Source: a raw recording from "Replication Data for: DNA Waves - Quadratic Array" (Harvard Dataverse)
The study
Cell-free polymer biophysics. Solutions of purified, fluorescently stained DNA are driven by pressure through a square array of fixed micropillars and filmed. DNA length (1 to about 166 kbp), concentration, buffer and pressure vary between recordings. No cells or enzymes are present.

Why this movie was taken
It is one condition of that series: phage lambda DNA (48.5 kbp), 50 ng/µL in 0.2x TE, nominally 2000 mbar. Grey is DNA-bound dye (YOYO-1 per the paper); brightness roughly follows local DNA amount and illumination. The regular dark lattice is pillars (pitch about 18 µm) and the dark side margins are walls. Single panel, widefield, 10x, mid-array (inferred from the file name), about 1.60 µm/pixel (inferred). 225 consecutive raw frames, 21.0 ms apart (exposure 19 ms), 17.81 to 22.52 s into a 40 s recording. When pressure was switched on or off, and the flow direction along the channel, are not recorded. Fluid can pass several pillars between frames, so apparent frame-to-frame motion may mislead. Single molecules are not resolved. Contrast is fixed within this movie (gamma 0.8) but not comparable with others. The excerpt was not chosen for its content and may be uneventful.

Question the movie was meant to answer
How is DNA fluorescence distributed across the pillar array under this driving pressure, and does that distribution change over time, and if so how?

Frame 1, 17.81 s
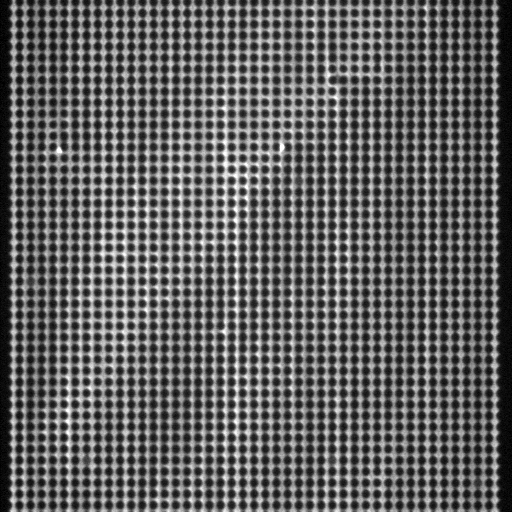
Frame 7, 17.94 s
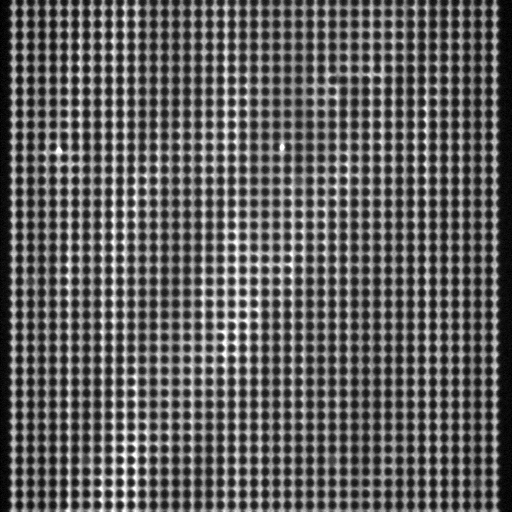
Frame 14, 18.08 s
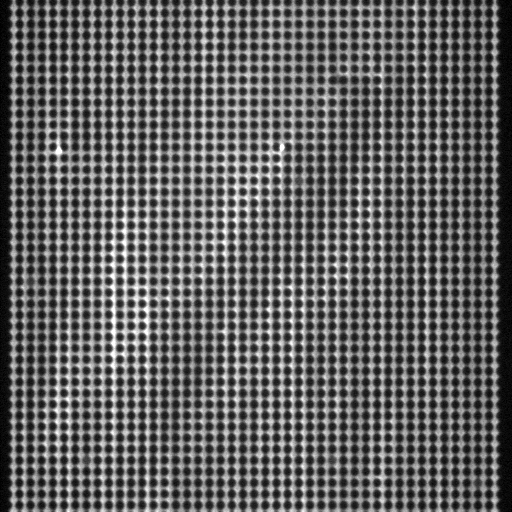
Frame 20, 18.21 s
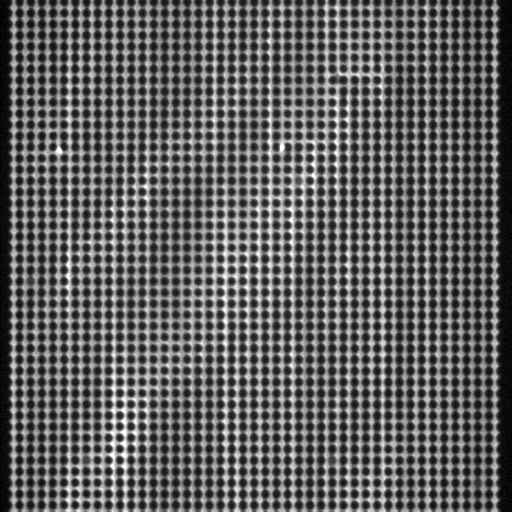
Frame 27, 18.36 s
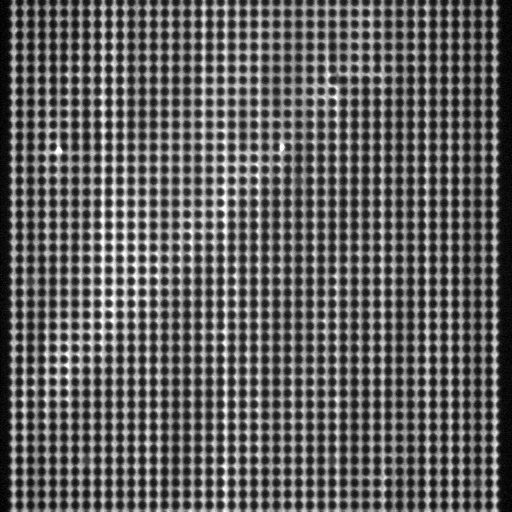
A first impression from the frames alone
All major bands choose one tilt although the square lattice permits its mirror image. Seen: every prominent band leans the same way and passes near the trapped spot and irregular pillar. Established symmetry: flow along a principal axis of an ideal square array does not favour either tilt. The earlier summary cites related work reporting both mirrored tilts. Inference: a defect, slight array misalignment, inlet asymmetry or long-lived memory of the first band selects the branch. If a single defect suffices, pillar placement could steer polymer waves.

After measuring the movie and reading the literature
Strong DNA waves lean one way; mirror hides
At one spot in a symmetric pillar array all 39 strong, slow DNA waves counted at three pressures leaned the same way, but at the two lower pressures a faint, much faster set of fluctuations leans the mirror-image way.

DNA molecules stretched between pillars store elastic energy, and the solution can organise into travelling bands. In a square array with flow along an axis, left- and right-leaning bands should be equally good.

The strong bands here are not even-handed. In the 2000 mbar movie 14 of 14 counted bands leaned '/', and so did 9 of 9 at 1500 and 16 of 16 at 3000 mbar. Power on the '/' side beat its mirror image in every frame of all three, and planted mirror-image bands were detected. Dividing by the mean image, or the choice of excerpt half, does not create this. All three recordings show the same merged pillar, so this is one site in one device.

The claim that the mirrored tilt is absent fails. Sorting by speed of fluctuation showed that above 0.35 cycles per frame the '\' tilt dominates at 2000 mbar (ratio 0.25-0.43) and more so at 1500 mbar (about 0.15), but not at 3000 mbar. It is weak, about 1% of brightness, and sits in the active zone rather than following whole-frame flicker. It lies near the sampling limit, so its true frequency and direction cannot be read, and an optical cause is unlikely but not excluded. The '/' rule also fails in the lower right quarter at 1500 and 2000 mbar and weakens at the top.

What sets the handedness is untested. Lattice-to-wall misalignment above 0.05 degrees is excluded. The right trapped spot is absent at 3000 mbar, yet the tilt stays. Bands sweep past the merged pillar and already lean below it. Lane shadows in 8 of 9 tests, and bands that move up faster at higher pressure, suggest flow is up the image and the defects lie downstream; that is inference. A fixed device asymmetry, a remembered spontaneous choice, or a limb of a larger pattern all fit. Restarts, reversed flow and other positions would separate them.

The source paper could not be opened. The nearest paper read, PMC10893274, describes diamond patterns with different wavelengths at different orientations and no local bias; PMC10603618 says mirrored waves are equally probable with circular pillars. So both tilts, and unequal scales, are known. What remains is a persistent handedness at one site over a two-fold pressure range, with the opposite tilt appearing only in fast, faint fluctuations at the two lower pressures.

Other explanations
1. MEMORY of one spontaneous choice kept between recordings. For: same device and site; pressure history unknown. Against: nothing in these files. About 25%.

2. POSITION IN A LARGER DIAMOND PATTERN. For: PMC10893274 describes a repetitive diamond pattern 'of waves with distinct wavelengths of different orientations', and the fast mirrored component fits two coexisting families. Against: millimetres of pattern passed without one slow '\' band at the counted patch, and the same paper states no local bias. About 20%.

3. VISIBLE DEFECT SELECTS THE TILT. For: the merged pillar at about (337,80) is in all three movies. Against: strong tilt below it, probably upstream; the right trapped spot is gone at 3000 mbar and the tilt persists. Long-range upstream influence is not excluded. About 8%.

4. LATTICE-WALL MISALIGNMENT. Rows -0.02, columns 0.01-0.02, walls -0.03 to 0.01 deg: none above about 0.05 deg. About 2%.

5. ARTEFACT. Slow bands: subtracting only the mean, subtracting nothing, and splitting the movie in half all keep '/' in every frame, so normalisation and excerpting do not make them. About 1%. Fast '\' component: near the Nyquist limit, so true frequency and direction are unknown (up/down split about even), and the 19 ms exposure weakens it. Lamp flicker is unlikely (no correlation with mean brightness, pattern follows the active zone) but not formally excluded; about 15% for that component alone.

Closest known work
PMC10893274 (opened) is nearest: waves in a quadratic array of circular pillars, a diamond pattern of waves with distinct wavelengths and different orientations, and no local bias in 30 s averages. Same: two oblique orientations with different scales. Differs: 400 ug/ml DNA; here the strong slow tilt and the corridor are biased at one site.

PMC10603618 (opened): circular pillars give mirrored waves with equal probability; designed triangular pillars impose one. Here one strong tilt without designed asymmetry.

PMC9709659 (opened): flow past one cylinder picks a side at random, with a very small imperfection term. Same idea, different fluid and geometry.

PMC9611613 (opened): viscoelastic effects in DNA-sorting arrays; no tilt selection in passages read.

PMC8537931 (not opened; abstract): designed asymmetric channel.

Left as new: persistent handedness of the slow family at one site over a two-fold pressure range, and the opposite tilt of fast fluctuations at the two lower pressures.

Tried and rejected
Rejected: lattice-wall misalignment above 0.05 deg; right trapped spot as necessary selector; bands anchored on defects; column-dependent speed shearing the bands (main strips 20-26 px/frame).
Went against the reading: lag-1 differences at 1500 mbar (0.75); fast '\' power; no preference bottom-right at 1500 and 2000 mbar and weak preference at the top; '/'-biased static mean; noisy per-frame shifts.
Not used: cross-channel arrival lags, inconsistent (11, 5, -12). First wake null used other rows and gave 5 of 9; replaced by same-row lanes, 8 of 9. Whole-frame structure tensor understates the lean (9-13 deg). A check returned nothing and was rerun.

